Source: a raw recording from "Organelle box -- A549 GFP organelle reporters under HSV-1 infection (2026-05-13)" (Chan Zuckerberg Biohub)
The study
Live A549 human lung adenocarcinoma cells, each well carrying one of eight GFP-tagged organelle markers, are left uninfected or infected with mCherry-tagged herpes simplex virus 1 (HSV-1) at MOI 3, and imaged on a spinning-disk confocal.

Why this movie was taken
It is one of 15 infected fields (well B4) for the VPS35 marker; 9 uninfected fields (well A4) are the controls. It was not selected for what it shows. Four panels of one field: top left, GFP-tagged VPS35 (retromer / endosomes), maximum projection that may not span the whole cell depth; top right, label-free phase, one plane; bottom left, the virus's mCherry, which fills infected cells, one plane; bottom right, Hoechst (DNA), one plane. Eight frames, at 0, 3, 6, 9, 12, 15, 18 and 21 h after virus was added; 0.352 µm per pixel. Cells can move, divide or detach unseen between frames. Fluorescence is shown at fixed contrast with gamma 0.7, and the brightest parts can saturate. Bleaching, drift and focus are not corrected. Fields of one well may overlap and are not independent replicates.

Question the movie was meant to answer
Over 21 h after virus addition, do the VPS35 signal, cell shape, viral mCherry and nuclear DNA stain change, and if so when and in which cells?

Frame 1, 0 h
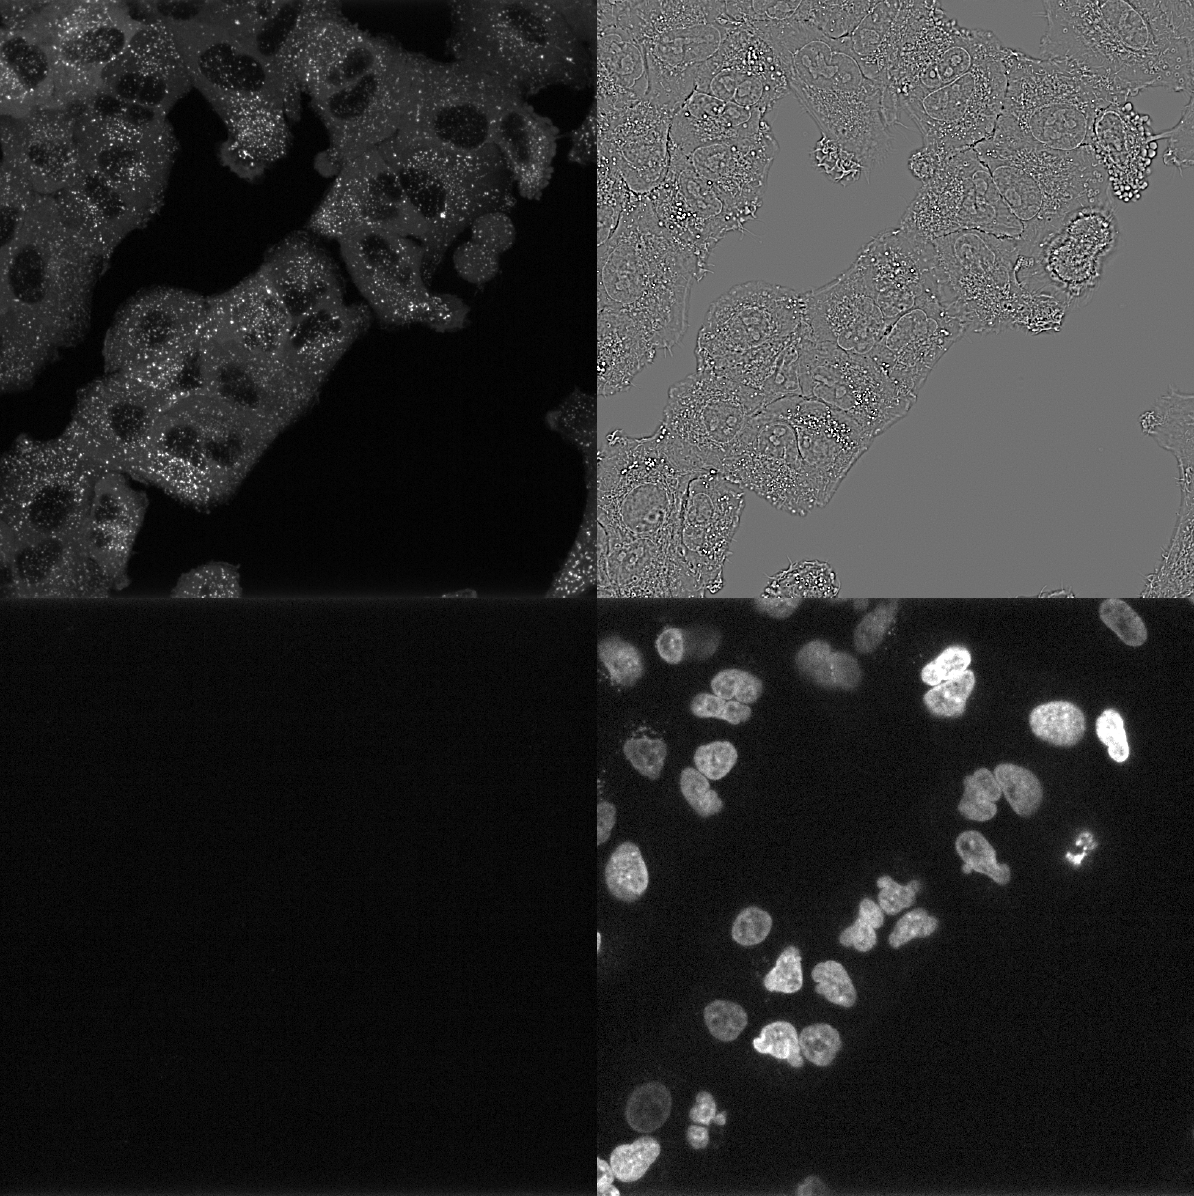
These A549 cells are a lung epithelial line growing as flat islands with bare substrate between them, and their retromer is at work on endosomes. VPS35 is the core scaffold of retromer, which is recruited from the cytosol onto endosomes and sorts cargo receptors back to the Golgi or plasma membrane before they reach lysosomes. Both pools appear here: many small VPS35 puncta, denser beside some nuclei, over a diffuse cytosolic haze that is excluded from the nuclei.

HSV-1 enters by fusing at the surface or from endosomes, then sends its DNA into the nucleus to be transcribed and replicated. New virions later acquire their envelope from cytoplasmic membranes, so infection could plausibly disturb endosomal sorting, nuclear organisation and adhesion.

At 0 h no cell shows viral mCherry, as expected before viral genes have been expressed; this cannot tell us which cells have taken up virus. Most cells are spread and in contact, with textured interphase nuclei. Several nuclei are lobed or fragmented, so irregular nuclei alone will not signify infection. At the right of the island, one rounded cell has condensed, clumped DNA, either mitotic or dying, and a granular neighbour has a compact, bright nucleus, probably stressed. Both predate any likely viral effect.

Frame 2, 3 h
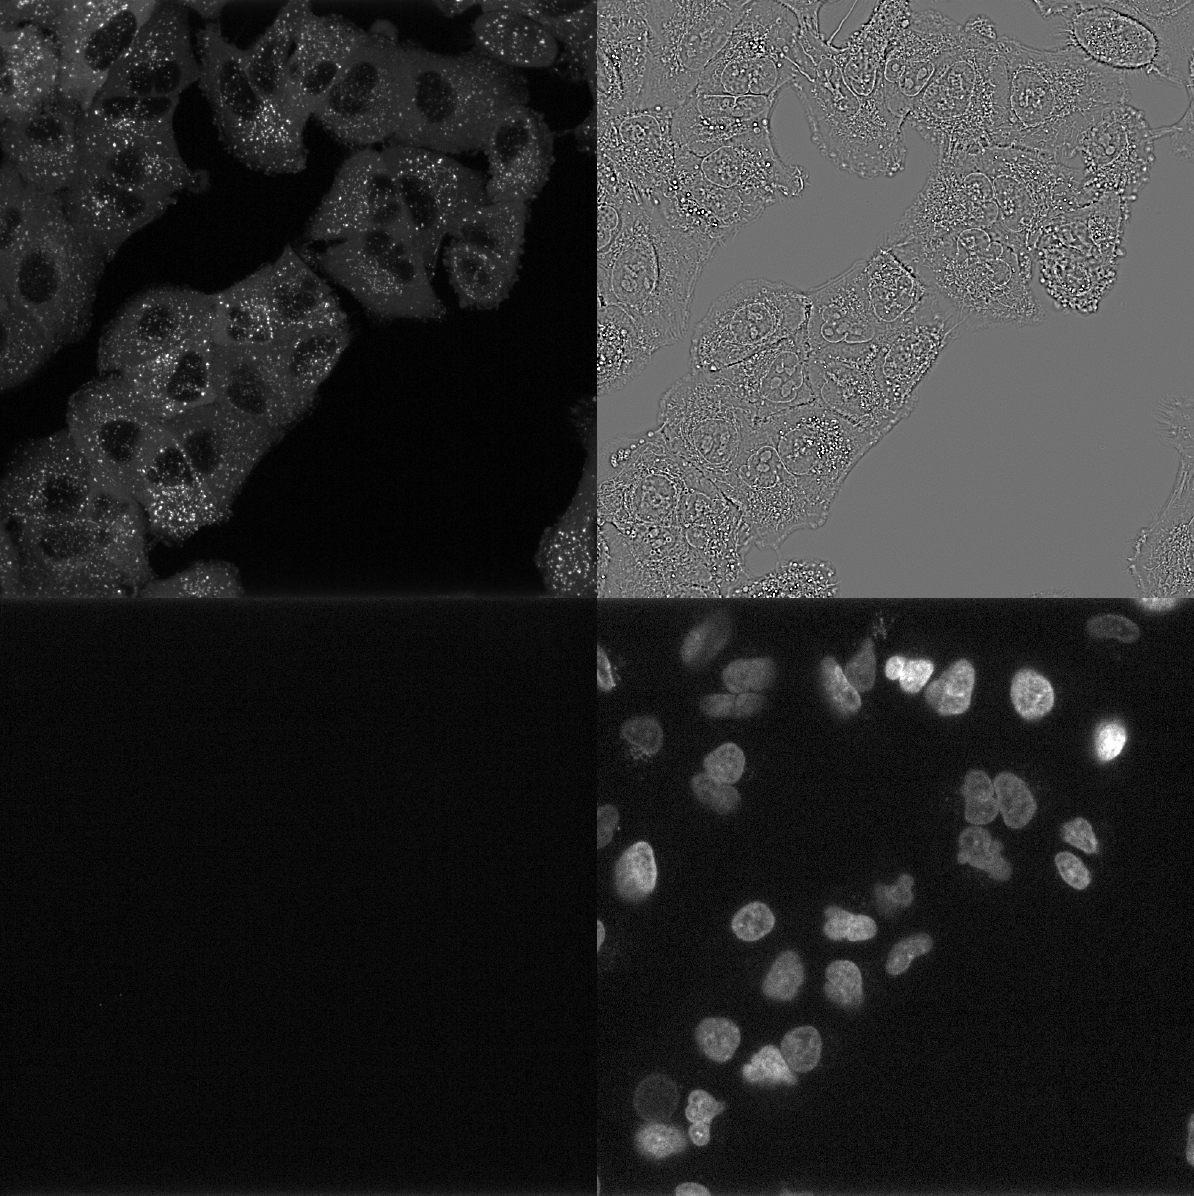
The A549 island is still carrying on its ordinary cell cycle and spreading, with no visible sign of viral takeover. Where one rounded cell held clumped DNA there are now two small, smooth nuclei side by side, so that cell was most likely in mitosis and has divided, not died. Its presumed daughters are settling back against the island and carry VPS35 puncta again around dark nuclei. The granular neighbour has also flattened, which weakens the earlier reading of stress, although its nucleus is still compact and bright.

No cell shows mCherry above background. HSV-1 genes usually start being expressed within hours of entry, so reporter protein may simply not have built up or matured yet. VPS35 remains on scattered endosomes; puncta look somewhat coarser in places, but no consistent redistribution stands out. Many nuclei stain more weakly with Hoechst while keeping their texture. Uninfected nuclei also dim over this interval, so dye loss, bleaching or focus could explain it and it is not evidence of viral chromatin remodelling.

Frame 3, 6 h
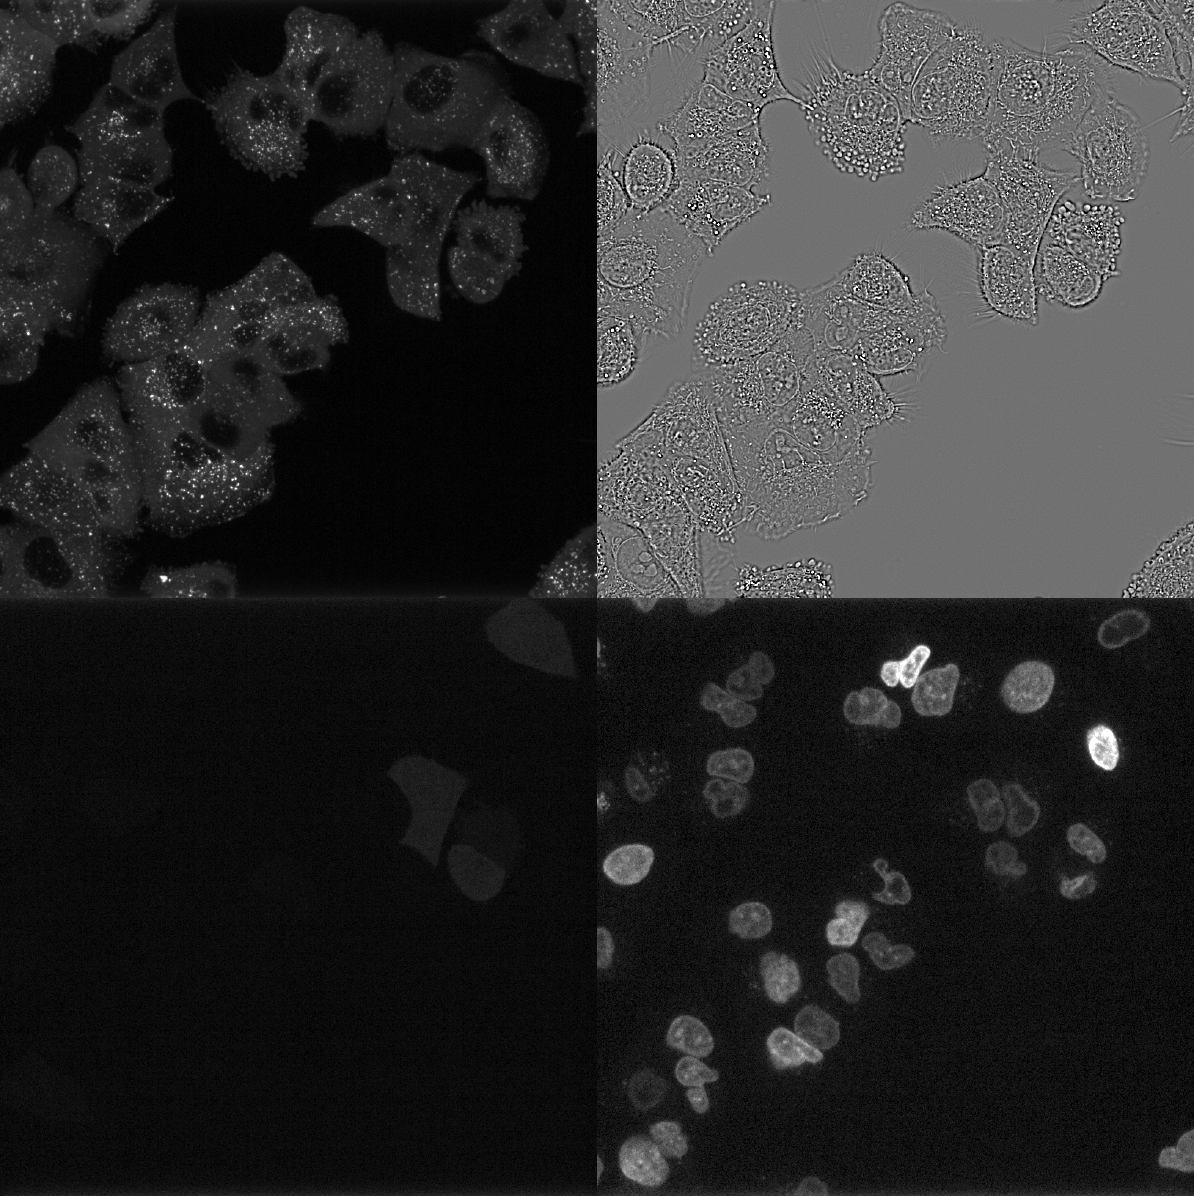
Viral gene expression has now become detectable, so at least some A549 cells have moved from silent entry to making viral reporter. mCherry fills one cell of the right-hand cluster, one rounded neighbour and a cell at the upper right, with a fainter signal in another neighbour. The uneven start probably reflects differences in viral dose and cell state; mCherry-dark cells may still be infected.

The nuclei of the clearly positive cells have changed too. Two now have DNA stain concentrated at the rim around a dim interior, and the rounded cell's nucleus is crumpled. HSV-1 replication compartments are known to push host chromatin outward (PMC6832731), but several mCherry-dark cells also have rimmed nuclei. They could be at an earlier reporter stage, or sharper focus could contribute.

Cells across the islands are pulling in, leaving spiky retraction fibres and wider gaps, consistent with weakening adhesion; uninfected cells are still spreading at this time. VPS35 signal per cell area has fallen by about a quarter since 0 h, in positive and dark cells alike, against 11 to 14% in uninfected fields. The extra dimming therefore accompanies exposure to virus but does not single out the cells already making reporter.

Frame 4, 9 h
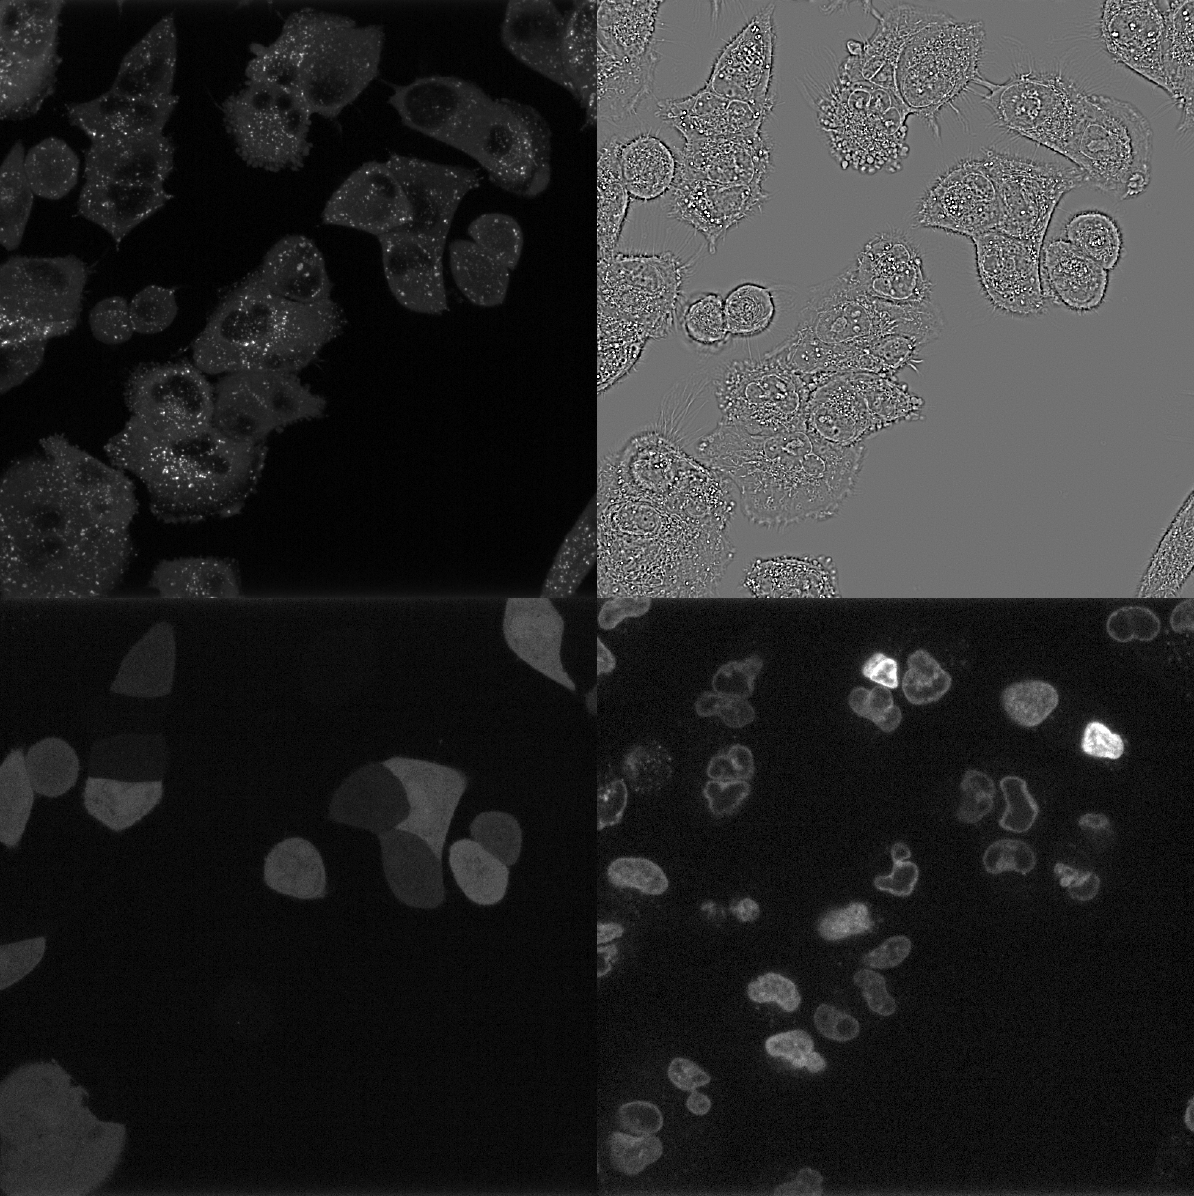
Viral gene expression is now spreading through the A549 population: mCherry has risen in the cells that led at 6 h and newly appeared in about ten others, at graded levels. Most of this is probably staggered expression from the initial high-dose inoculum, since new virions would barely have had time to spread.

Several nuclei that were rimmed but mCherry-dark at 6 h now lie in positive cells, and the brightest cells have the emptiest nuclear interiors. This favours viral replication compartments pushing host chromatin aside, partly before the reporter shows. One mCherry-dark cell has apparently divided into two small, round, touching cells, so its cycle was not yet blocked.

At the lower left, uniform mCherry spans several nuclei where cell borders were visible earlier, possibly through virus-driven fusion, although overlap could mimic it. This region keeps many VPS35 puncta while the positive right-hand cluster has few. Across the field, though, positive and dark cells carry similar VPS35 haze and puncta density, and both have dimmed, so reporter level does not yet predict how much retromer a cell retains.

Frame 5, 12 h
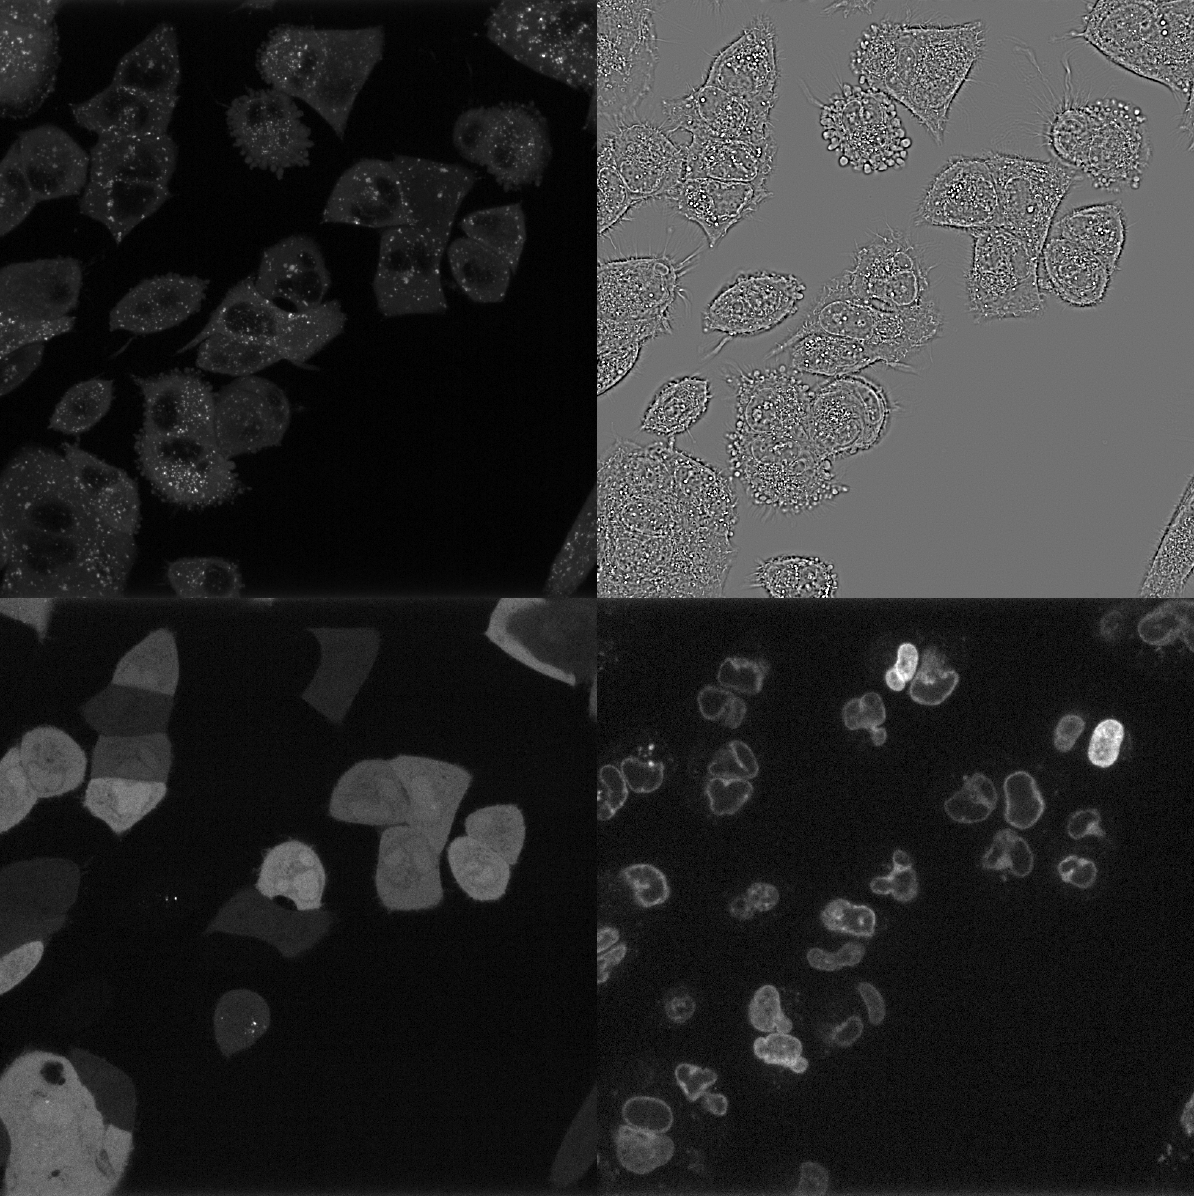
The virus is now expressing its genes in most A549 cells of the field: mCherry has risen in nearly all the earlier positives, and about half a dozen neighbours have newly turned dimly positive. By 12 h, early progeny could also contribute to these late starters.

One cell at the left edge of the field gives the clearest sequence. Its nucleus was evenly filled at 9 h and is now a DNA rim around a hollow interior, just as its mCherry first appears. Replication compartments expanding and pushing chromatin outward would explain this. A newly positive cell in the upper group likewise has a crescent nucleus, while its mCherry-dark neighbour keeps compact, bright DNA.

The small round pair seen at 9 h has given way to one spindle-shaped cell with two adjoining nuclei, so the daughters probably failed to separate or fused again. Two bright mCherry specks lie over one of these nuclei though the cytoplasm is almost dark, perhaps viral protein assembling in the nucleus.

Cell shape does not track the reporter: several dark cells contract and bleb, whereas rounded positives have flattened. VPS35 has continued to dim in reporter-positive and dark cells alike. A sharp mCherry step at the lower-left mass shows that any fusion there excludes at least one neighbour.

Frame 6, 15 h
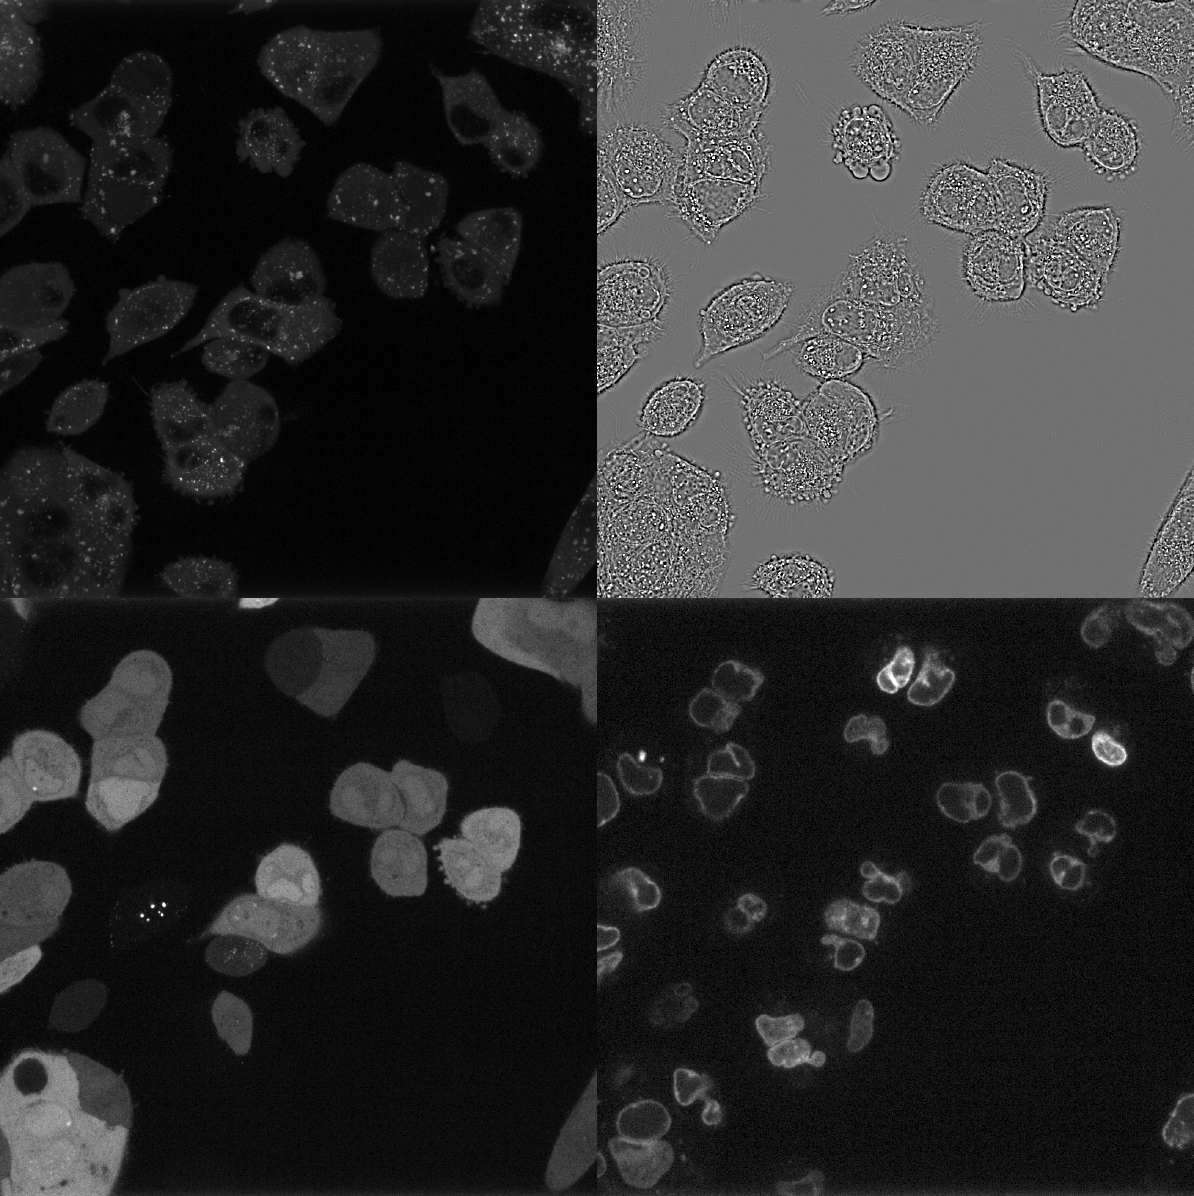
Viral gene expression has reached several of the late A549 cells, and parts of the infected population are rounding up. In the upper pair, the formerly dark partner with compact DNA now shows dim mCherry, and its nucleus has opened into a bright rim around hollows. The cell below the central cluster has gone the same way, its filled nucleus becoming a ring, as has the weakly stained nucleus at the upper right, where mCherry is only just detectable. This strengthens the link between infection and chromatin displacement. mCherry is bright inside several hollows, so they are protein-accessible nucleoplasm, probably replication compartments, not empty holes.

The right-hand positive trio has contracted, and one of the adjoining pair is blebbing, probably through cytoskeletal and adhesion loss. A mCherry-dark blebbing cell has also shrunk, so death without detectable reporter remains possible.

In the binucleate spindle cell the bright mCherry specks have multiplied over both nuclei, which are themselves hollowing. They are more likely nuclear viral assemblies than ingested material, despite the faint cytoplasm.

VPS35 is fading across the field, to about half its starting level per cell area against about four-fifths in uninfected fields. In the upper-left positive cells, scattered puncta have given way to a few large clumps, so endosomes are probably clustering as retromer signal declines.

